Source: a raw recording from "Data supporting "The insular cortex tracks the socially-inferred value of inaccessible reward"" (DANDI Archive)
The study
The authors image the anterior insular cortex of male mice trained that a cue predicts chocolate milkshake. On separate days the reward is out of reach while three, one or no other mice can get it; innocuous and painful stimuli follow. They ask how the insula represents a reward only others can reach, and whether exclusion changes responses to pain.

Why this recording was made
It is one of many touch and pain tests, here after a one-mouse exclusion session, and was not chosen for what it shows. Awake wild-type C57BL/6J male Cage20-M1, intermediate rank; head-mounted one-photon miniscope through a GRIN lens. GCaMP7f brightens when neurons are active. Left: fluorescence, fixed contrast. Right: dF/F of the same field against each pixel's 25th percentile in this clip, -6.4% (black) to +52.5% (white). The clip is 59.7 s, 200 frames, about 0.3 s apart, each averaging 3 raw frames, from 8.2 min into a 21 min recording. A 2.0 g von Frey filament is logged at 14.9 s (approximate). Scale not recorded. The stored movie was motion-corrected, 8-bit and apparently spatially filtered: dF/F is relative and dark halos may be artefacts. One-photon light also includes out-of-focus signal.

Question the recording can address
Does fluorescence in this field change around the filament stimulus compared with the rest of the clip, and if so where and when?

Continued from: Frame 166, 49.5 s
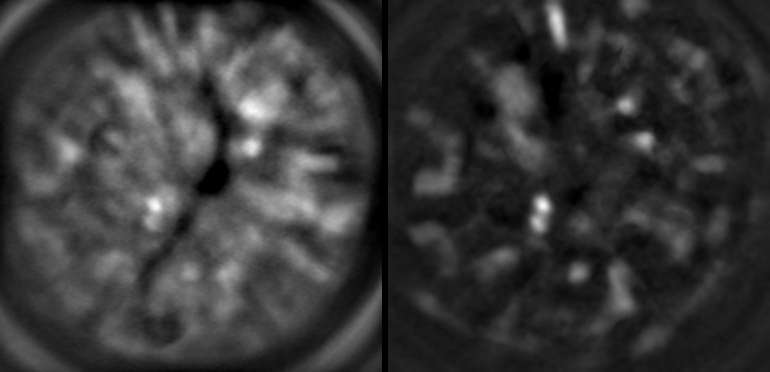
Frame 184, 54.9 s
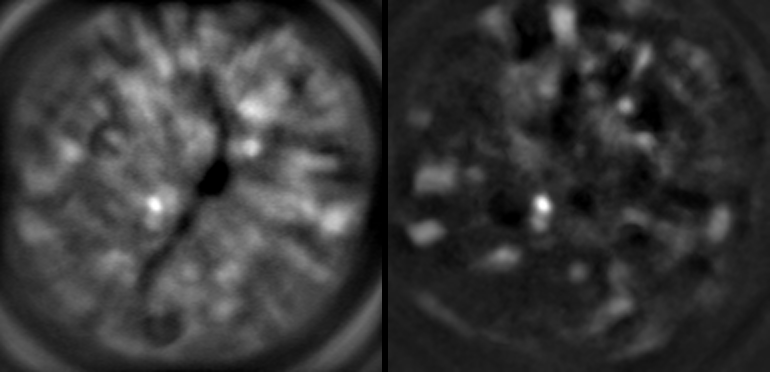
Insular activity keeps trading between cells 35-40 s after the logged touch. In the touching pair, the leading soma stays near the display's upper limit while its neighbour steadily dims. Their divergence further supports separate neurons, one probably still firing as the other quiets and pumps clear its calcium.

On the pair's side, an elongated source toward the lower vessel peaks around 50.4-51.3 s and then fades, while a group near the field's edge strengthens from 51.3 s and eases by 54.9 s. At the opposite edge, a source climbs from about 51.3 s, also in raw fluorescence, favouring renewed calcium entry. The round source and streak across the lower vessel weaken.

The broad patch beside the upper vessel fades as dark dF/F along the vessel partly fills, then deepens again. Across it, a narrow source appears by 53.1 s and a diffuse patch grows amid deepening dark areas. These paired gains and losses suggest tissue movement or vascular change alongside firing, and still no touch-locked surge.

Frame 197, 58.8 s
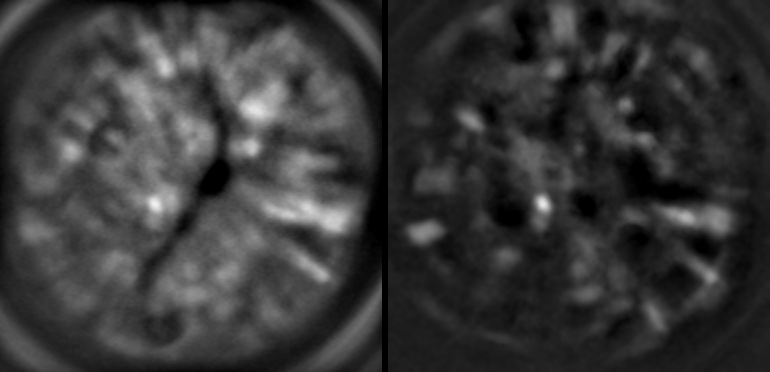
Insular activity, or tissue movement resembling it, changes most across the vessel near the field's edge 40-44 s after the logged touch. A streak there emerges at 57.0 s, climbs quickly to 58.2 s and merges with the rising source at the edge, also in raw fluorescence. Repeated firing could explain this, but the adjoining dark dF/F area deepens, and thinner radial streaks and an arc along the rim appear from about 56-57 s. This shared pattern favours a tissue or focus shift as a substantial contributor.

On the opposite side, the touching pair's leading soma dims gradually, probably as its firing slows and pumps clear calcium. The elongated source below it fades too, while a compact source nearer the upper edge emerges at 57.6–58.2 s and strengthens by 58.8 s, another local hand-off.

These late shifts matter for reading the touch: similar changes come long before and long after it, and several gains around it had already begun, so this single trial shows no distinct touch response.

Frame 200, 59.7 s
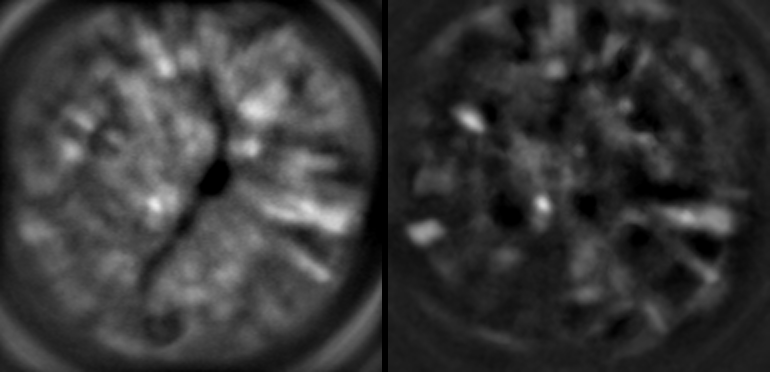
Insular activity ends the clip as it began, with single cells rising while others quiet, 44-45 s after the logged touch. The source that emerged at 58.2 s climbs steadily through 59.7 s into a sharp, elongated spot, also brighter in raw fluorescence. Its neuron is probably still firing, so calcium enters faster than pumps remove it. The dark dF/F spot on its vessel side was already present and could be a filtering halo, so it need not mean a silenced neighbour.

The touching pair's leading soma dims only slightly, consistent with slow calcium clearance or some continued firing. Across the vessel, the edge source and its merged streak largely hold, while the thinner radial streaks weaken together. Their shared fading fits a partly reversible tissue or focus shift, though declining firing could add to it.

This late rise, far from the filament, again shows that a local transient after touch is not by itself evidence of a touch response.

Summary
Insular neurons are active in changing combinations. Calcium enters with spikes, GCaMP7f brightens, and pumps clear the calcium; here the signal typically takes about 6 s to fall by half, far longer than the indicator itself needs (about 0.1 s in mouse visual cortex, PMC10060165). Activity was already present at 0 s, strongest in a source to the side of the lower vessel, and passed between cells before the touch, with one fast rise at 9.0–9.6 s. Around the filament logged at 14.9 s, some sources strengthened, several from 13–14 s, while others faded.

The hand-offs then continued. One neuron rose from 21.6 s and dominated until about 29 s, a group across the lower vessel built up by 28.8 s, and a touching pair of probable somata, active from 40.8 s, exchanged the lead twice between 45 and 47 s. New sources were still rising at 59.7 s. The spatial pattern's similarity to itself halved within 5–8 s, and the sets active 14 s apart share little. Straight-edged steps, streaks and deepening dark areas suggest that small shifts, focus or blood-volume change also shaped the signal.

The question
The movie answers this partly. Fluorescence does change around the stimulus, locally and in both directions, with no field-wide surge. Most of the rise in the brightest source's upper part, and in a compact source across the upper vessel, precedes 14.9 s, as does half of that in a patch across the lower vessel. An elongated source beside that patch fits the touch best, climbing from 2% at 14.4 s to 30% at 17.4 s, with smaller gains in two sources flanking the upper vessel.

Together these do not stand out from the rest of the clip. Over 2-s windows, 1.7% of the field gains more than 10 points of dF/F at the touch, more than at most times (median 0.9%) but less than at about 5 s (2.6%). The touch time is approximate, and there is one trial with no behavioural view, so a small evoked response can be neither shown nor excluded. Nor can the clip test any effect of exclusion.

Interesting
1. Touching probable somata exchanged the lead: the first rose from 40.8 s, its neighbour led from about 45.3 s, and the first led again from 47 s. Both stepped up together at 46.2 s, which favours shared input or spilled light over strict alternation; chance remains possible. I am fairly confident they are two cells, but not that they interact. Source extraction and correlation across the full 21 minutes, then paired recordings or two-photon imaging, would test this.

2. Nearly all sources decay over several seconds, also in two other recordings of this dataset, one from the same mouse. This could mean sustained firing, slow clearance in strongly expressing cells, overlapping out-of-focus light, or slow focus drift. Because it is general, a link to this animal's state is a guess. Spike inference with a known decay, a calcium-independent reference channel, and pupil and motion recordings would help.

3. A bright line along one wall of the lower vessel, faintly present at 0 s, returned from about 28 s, was strongest and longest at 35–36 s, retracted by about 43 s and briefly strengthened again near 47 s. The vessel beside it kept its position and nearly its width, and the opposite wall did not darken, so a sideways shift is unlikely. A process or cell along the wall, a one-sided wall change or a focus change remain; I cannot separate these. A reference channel and labelled plasma would.

